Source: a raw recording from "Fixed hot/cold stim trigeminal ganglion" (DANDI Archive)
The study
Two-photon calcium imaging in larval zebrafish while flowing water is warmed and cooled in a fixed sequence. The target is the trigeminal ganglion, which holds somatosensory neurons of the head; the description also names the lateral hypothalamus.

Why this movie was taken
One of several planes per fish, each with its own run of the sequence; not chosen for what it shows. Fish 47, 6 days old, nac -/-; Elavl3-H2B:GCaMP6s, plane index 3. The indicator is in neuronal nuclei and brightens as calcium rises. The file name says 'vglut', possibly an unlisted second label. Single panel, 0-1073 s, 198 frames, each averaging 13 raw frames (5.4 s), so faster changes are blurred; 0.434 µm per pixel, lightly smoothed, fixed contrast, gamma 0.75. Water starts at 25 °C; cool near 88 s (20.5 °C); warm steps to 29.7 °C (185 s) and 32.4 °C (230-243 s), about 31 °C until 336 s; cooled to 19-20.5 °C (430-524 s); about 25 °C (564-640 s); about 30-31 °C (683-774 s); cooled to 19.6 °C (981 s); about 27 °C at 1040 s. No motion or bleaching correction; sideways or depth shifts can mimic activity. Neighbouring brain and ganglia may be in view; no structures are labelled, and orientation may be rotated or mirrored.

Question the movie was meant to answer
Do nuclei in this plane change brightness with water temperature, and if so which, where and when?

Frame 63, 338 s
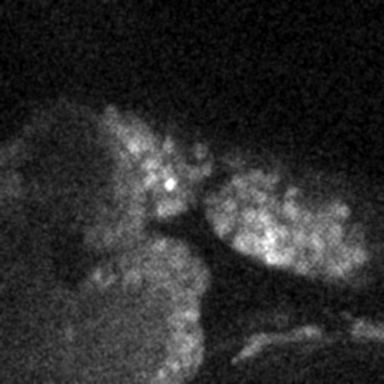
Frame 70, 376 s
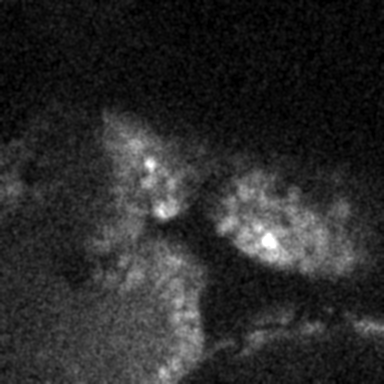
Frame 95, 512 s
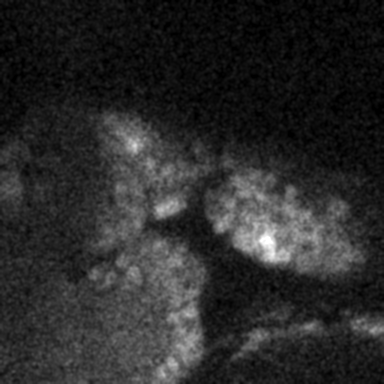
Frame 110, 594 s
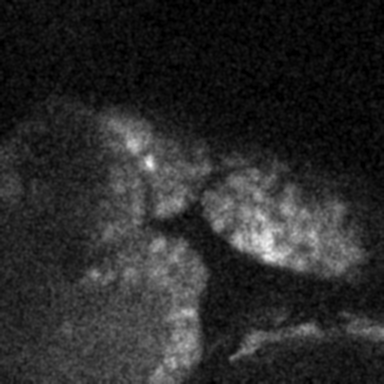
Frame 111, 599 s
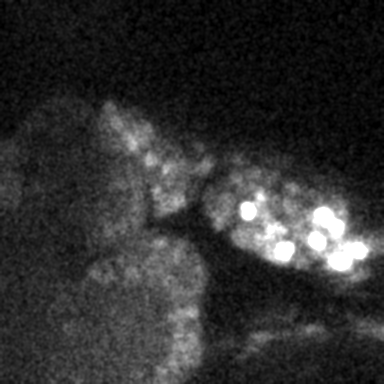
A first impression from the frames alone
Two brain nuclei hold a sustained warm signal while the cluster only bursts. Both nuclei are raised in both warm periods (about 207-360 s and 692-806 s) and low in cold and 25 °C water. Similar-looking sections at 571-648 s show them dim, so refocusing alone does not explain the rise. The sampled cluster cells give brief flares, so a lasting warm signal would need central integration, input from cells outside this plane, or local thermosensitivity. The source is inferred.

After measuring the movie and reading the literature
Brain cells stay on in warmth, ganglion flickers
In two of three young zebrafish, a few brain cells beside the head's touch-and-temperature ganglion stayed bright through most of two warm periods, none of the ganglion cells sampled did so, and movement of the tissue in and out of focus does not by itself explain the difference.

What is missing comes first: no z-stack, calcium-insensitive label, behaviour trace or ablation is available. The changes are seen; their cause is untested.

The larva's water is held warm twice. In the brain lobe beside the ganglion-like cluster, a mid-lobe nucleus rises from about 0.26 to 0.82 and 0.70 and an upper-border one from about 0.15 to 0.37 and 0.39; both are dim in cold and at 564-640 s in 25 °C water. The first reader's times are right.

Focus is a real worry, since tissue texture shifts with temperature. I paired each warm frame with the 25 °C frames whose lower-brain texture matched best, the same way for lobe and ganglion. The mid nucleus keeps ratios of 3.21 and 2.68, the upper 2.41 and 2.52, and they exceed 1.5x in at least 95% of warm frames. Four of 23 lobe nuclei pass a 70% criterion; 0 of 36 ganglion nuclei do.

Across six planes of three fish, 12 of 127 lobe maxima and 0 of 190 ganglion maxima pass; fish 45, where the lobe is not clearly in view, has none. Cells may recur between planes of fish 47. Two counts narrow the claim: only 37 of 190 ganglion maxima flare strongly in warmth, so 'the cluster only bursts' is too broad, and two plane-4 ganglion nuclei reach 1.46-1.58, above 1.5x in 44-48% of frames. A graded ganglion signal is therefore possible.

Could processing have made this? Each movie is one optical section, not a projection. Averaging 5.4 s can merge frequent bursts into an apparently steady signal, in lobe and ganglion alike, so 'sustained' means frame after frame at 5.4 s, not continuous firing. Smoothing and fixed contrast do not create the difference; saturation is minor.

On mechanism, a leaky sum of all ganglion bursts fits poorly (R2 0.28, 0.41), and bursts at 76, 599 and 997 s leave no lasting rise. But bursts counted only above 27 °C fit at 0.65 and 0.71, near a filtered temperature step (0.76, 0.83). Warm-selective integration thus stays open, with unseen or graded afferents, a heat-driven motor state and local thermosensitivity. Some bursts may be movement: the 599 s one comes with a sideways jump.

The record reports no results and ten searches found no source paper. PMC10310322, the nearest opened, describes slow, rate-coding and cold-excited absolute-temperature brain neurons, cites integrators, and says ganglion coverage was poor. Lasting central temperature coding is a known kind; the side-by-side comparison is the new part, unless Haesemeyer 2018, which could not be opened, already shows it.

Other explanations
1. Refocusing or drift alone, about 8%. Depth follows temperature, but matched 25 °C frames lack the signal, neighbours stay near 1.1, and other planes show it. No z-stack to close it.
2. Indicator temperature dependence, about 2%: (134,143) in the same lobe stays 0.53-0.61.
3. Central integration of the visible ganglion bursts. Unselective: about 7%; leaky sum R2 0.28-0.29 (mid), 0.41 (upper), and no lasting rise after bursts at 76, 599 and 997 s. Warm-selective: about 20%; counting only bursts above 27 °C raises R2 to 0.65 (tau 60 s) and 0.71 (tau 40 s), close to a filtered 27.5 °C step (0.76, 0.83). The gate itself contains temperature, so this fit cannot separate the two.
4. Tonic or graded warm input from ganglion or body afferents, mostly out of plane: about 40%. The plane-4 ganglion nuclei favour it. Not testable here.
5. Local thermosensitivity: about 15%. Needs ablation.
6. Heat-driven swimming or arousal: about 15%. The 599 s burst coincides with a 2.1-pixel jump and left no lasting rise, but a tonic motor state is not excluded.
Percentages in 3-6 concern the source of the signal and overlap with the best explanation.

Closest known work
Nearest opened: PMC10310322 (Costabile et al. 2023, passages read), calcium imaging of larval zebrafish under temperature stimuli. Same: central temperature neurons with slow receptive fields; a cluster coding absolute temperature, cold-excited, mainly hind- and midbrain; cites earlier rate-of-change (Haesemeyer 2018) and temperature-integrating neurons (Haesemeyer 2019). Differs: states that it did not cover the trigeminal ganglion well. Left as new: ganglion and adjoining brain compared in one section under long warm holds, with warm- rather than cold-excited lasting cells.
PMC12151342 (Anderson et al. 2025, passages read): behaviour plus modelling of earlier neurons; no ganglion imaging in the passages read.
PMC5985529 (Haesemeyer et al. 2018): not available. From memory it compares ganglion and hindbrain heat responses, adapting and sustained; an untested lead that may already contain this contrast.
PMC10849091 and PMC4669073: not available.
PMC7993995 (abstract in a check, not opened): mouse parabrachial cells responding to sustained but not acute noxious stimuli; similar principle, other animal and stimulus.

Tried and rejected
- Refocusing as the sole cause: texture matching in two versions with a warm-warm ceiling. The same test removes most slow ganglion changes.
- Sideways drift (up to about 6 px): registered globally and locally.
- Saturation, repeated frames: minor, none.
- Unselective burst integration: poor fit. My earlier broader rejection of integration is withdrawn, since warm-gated bursts fit nearly as well as temperature.
- Fish 45: its 'warm' lobe peaks mostly follow refocusing; one nucleus, (63,117), gives 1.20/2.08 but lasts in only 12% of frames. Not counted.
- Three ganglion maxima in plane 1 and four in fish 45 exceed 1.5x in cold; not pursued.
- Same-cell identity across planes 3-5 is suggestive, not established.

